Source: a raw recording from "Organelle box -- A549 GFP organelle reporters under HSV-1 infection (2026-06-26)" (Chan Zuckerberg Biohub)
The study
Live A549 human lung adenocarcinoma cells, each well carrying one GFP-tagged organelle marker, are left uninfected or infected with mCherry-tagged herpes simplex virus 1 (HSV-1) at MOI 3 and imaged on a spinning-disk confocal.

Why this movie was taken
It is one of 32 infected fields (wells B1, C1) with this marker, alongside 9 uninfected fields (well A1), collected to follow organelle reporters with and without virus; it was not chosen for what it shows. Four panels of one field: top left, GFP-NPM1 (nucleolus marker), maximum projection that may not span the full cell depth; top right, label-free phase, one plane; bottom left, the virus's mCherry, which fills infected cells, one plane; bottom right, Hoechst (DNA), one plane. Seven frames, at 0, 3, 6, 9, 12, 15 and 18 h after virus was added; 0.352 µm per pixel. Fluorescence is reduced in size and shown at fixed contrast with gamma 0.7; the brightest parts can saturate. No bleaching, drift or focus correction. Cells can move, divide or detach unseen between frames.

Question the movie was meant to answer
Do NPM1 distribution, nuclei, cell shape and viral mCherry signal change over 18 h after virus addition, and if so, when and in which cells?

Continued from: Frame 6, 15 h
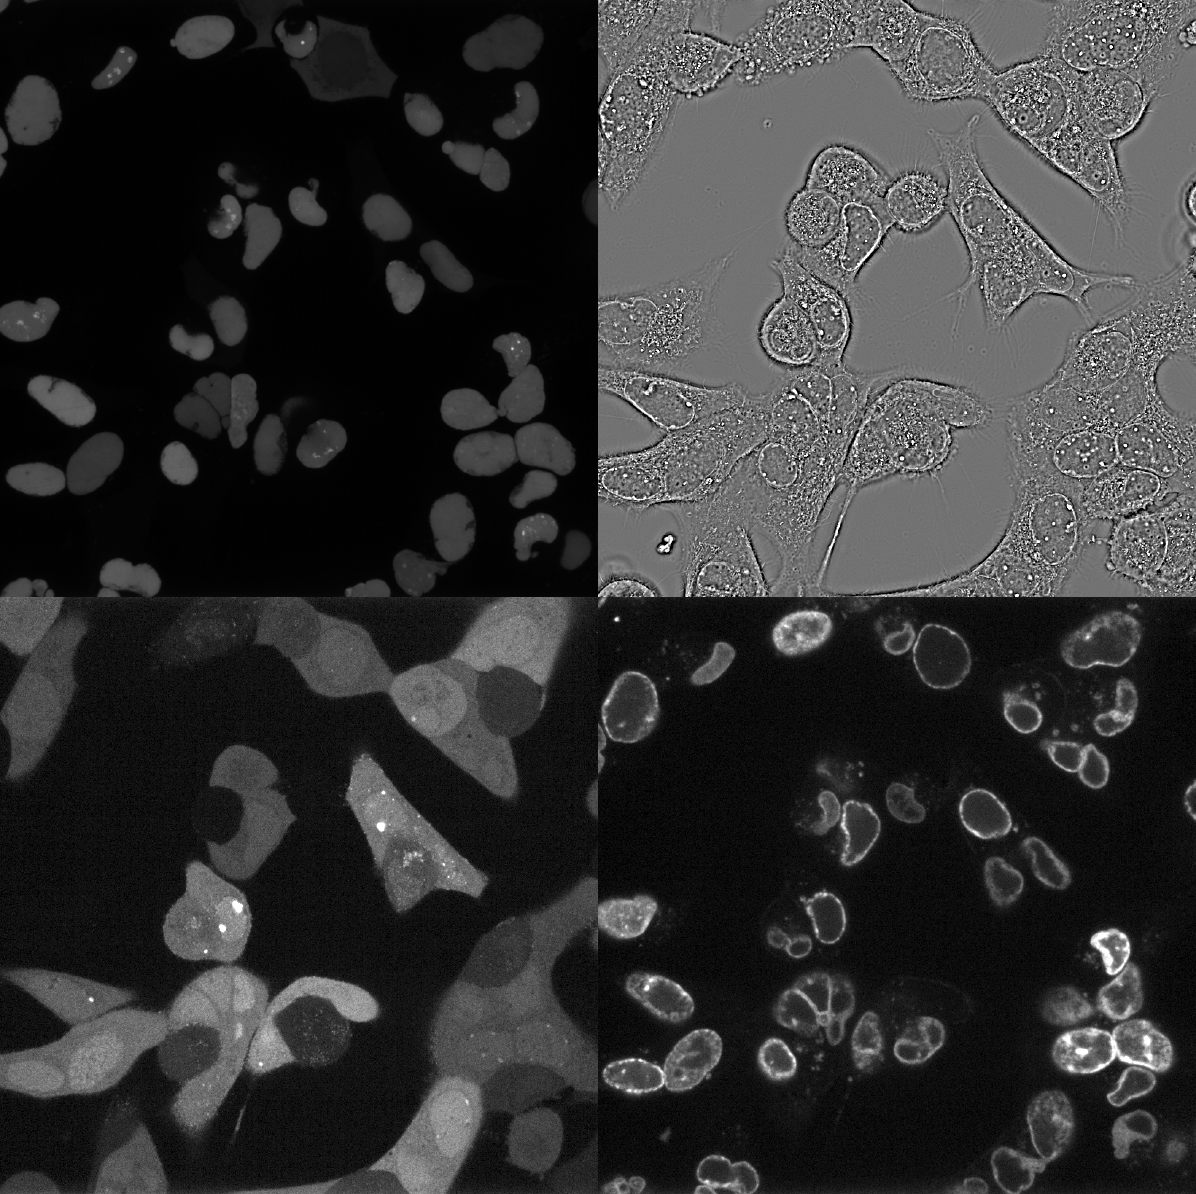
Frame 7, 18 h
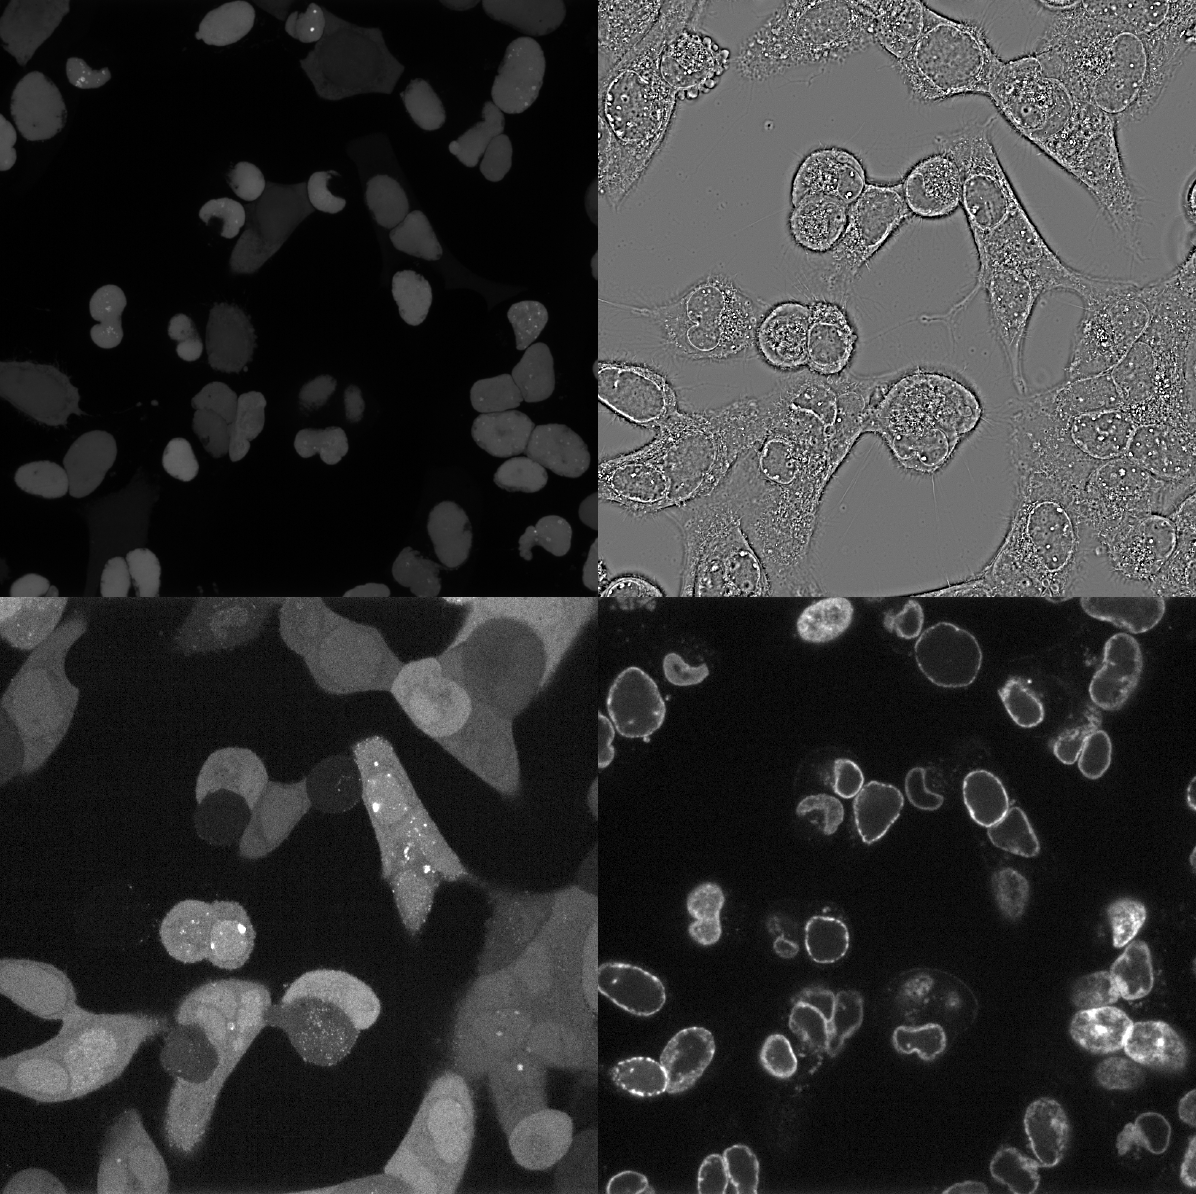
NPM1 escape is spreading to more infected cells. In the lower cell of the central cluster, the rounded mCherry-positive cell below it and probably one at the left edge, GFP-NPM1 has gone within 3 h from a nuclear pool to a dim signal through nucleus and cytoplasm; only a trace was outside the nucleus before. The dimming fits dilution into a larger volume, although loss of protein could add to it. In the triangular cell and one at the lower edge the leak is slighter, with nuclei still much brighter than cytoplasm. The escaping nuclei keep nearly complete Hoechst rims, so the barrier or transport seems to fail before chromatin collapses. The upper-edge nucleus remains NPM1-poor and has swollen further.

Infection still advances elsewhere. The triangular cell's neighbour is now strongly mCherry-filled, and a round cell beside them shows faint mCherry with newly hollow, crescent-shaped chromatin. In the crowded cluster, two mCherry-positive nuclei keep brightly filled chromatin although their NPM1 is almost even, so dispersal does not require hollowing. The curved spindle remnant has rounded over faint DNA and GFP clumps, either collapsing nuclei or nuclei lifted out of the imaged plane.

One nearly mCherry-dark cell has moved into the gap with filled chromatin and a few small NPM1 bodies. Timing therefore differs greatly between cells: dispersal comes early, hollowing usually accompanies it, and escape follows in only a subset.

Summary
GFP-NPM1 marks the nucleolus because it binds rRNA and nucleolar proteins; when those contacts fail, it spreads through the nucleus. At 0 h many A549 nuclei held compact bodies, but some were already diffuse. By 3 h many bodies had loosened without detectable mCherry, a change absent from uninfected fields. At 6 h a few cells became mCherry-positive, and some of their nuclei hollowed, with Hoechst confined to a rim. Expanding HSV-1 replication compartments probably pushed host chromatin outward, though none was labelled. At 9 h roughly a dozen cells were positive, many with hollow nuclei and even NPM1; later, mCherry brightened and lagging neighbours followed the same course. From 12 h NPM1 entered the cytoplasm in two cells, and by 18 h in several more, while Hoechst rims persisted and one such nucleus swelled by about two-thirds in area. This suggests altered transport or a leaky envelope before chromatin collapse. Many cells retracted or rounded and gaps widened, yet some infected cells stayed spread and at least one nearly mCherry-dark cell still migrated.

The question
Largely answered at the level of wells. All four features change. NPM1 loosens by 3 h, before detectable mCherry; mCherry and chromatin hollowing appear in a few cells at 6 h and spread by 9 h; NPM1 escape starts at 12 h and extends through 18 h in a subset of infected cells. Cell-free area rises from about 7% to 25% by 9 h. In two uninfected fields, nucleoli stay compact, chromatin stays filled and gaps close through 18 h, whereas two other infected fields, one from a second well, repeat the loosening, hollowing and retraction. The early loosening and retraction are therefore associated with infection, even in mCherry-dark cells. Cell by cell the link is looser: mCherry-filled outlines at 6 and 9 h also cover nuclei that still keep bodies and filled chromatin, probably after fusion or overlap. Variable starting NPM1, three-hour gaps, a single uninfected well and no viral replication marker leave the mechanism open.

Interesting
1. NPM1 escapes from nuclei with persistent DNA rims (12–18 h). The upper-edge nucleus becomes NPM1-poorer than its cytoplasm as it swells, while other cells show only a slight leak. Most hollow nuclei remain NPM1-filled, so exclusion by replication compartments alone is unlikely; export or cytoplasmic retention may contribute. The escape is clear, its cause uncertain. Test with a lamin marker, an inert nuclear reporter and export inhibition.

2. Rounded mCherry-dark or faint cells sit in notches of bright cells (9–18 h). Several turn positive in place within 3–6 h. They may be infected late, overlapping, fusing or partly engulfed. The arrangement is clear, its meaning uncertain. Test with membrane-labelled z-stacks and early viral protein staining.

3. Crescent nuclei appear in rounded, mCherry-dark or faint cells (12–18 h). Both DNA and NPM1 are missing from the concavity, unlike typical hollow nuclei where NPM1 fills the DNA-poor interior. Similar crescents occur in two other infected fields but were not seen in two uninfected ones. A vacuole may indent the nucleus, or this may be early death. Confidence is moderate that this is a distinct state. Test with lamin, ICP8 and caspase markers.

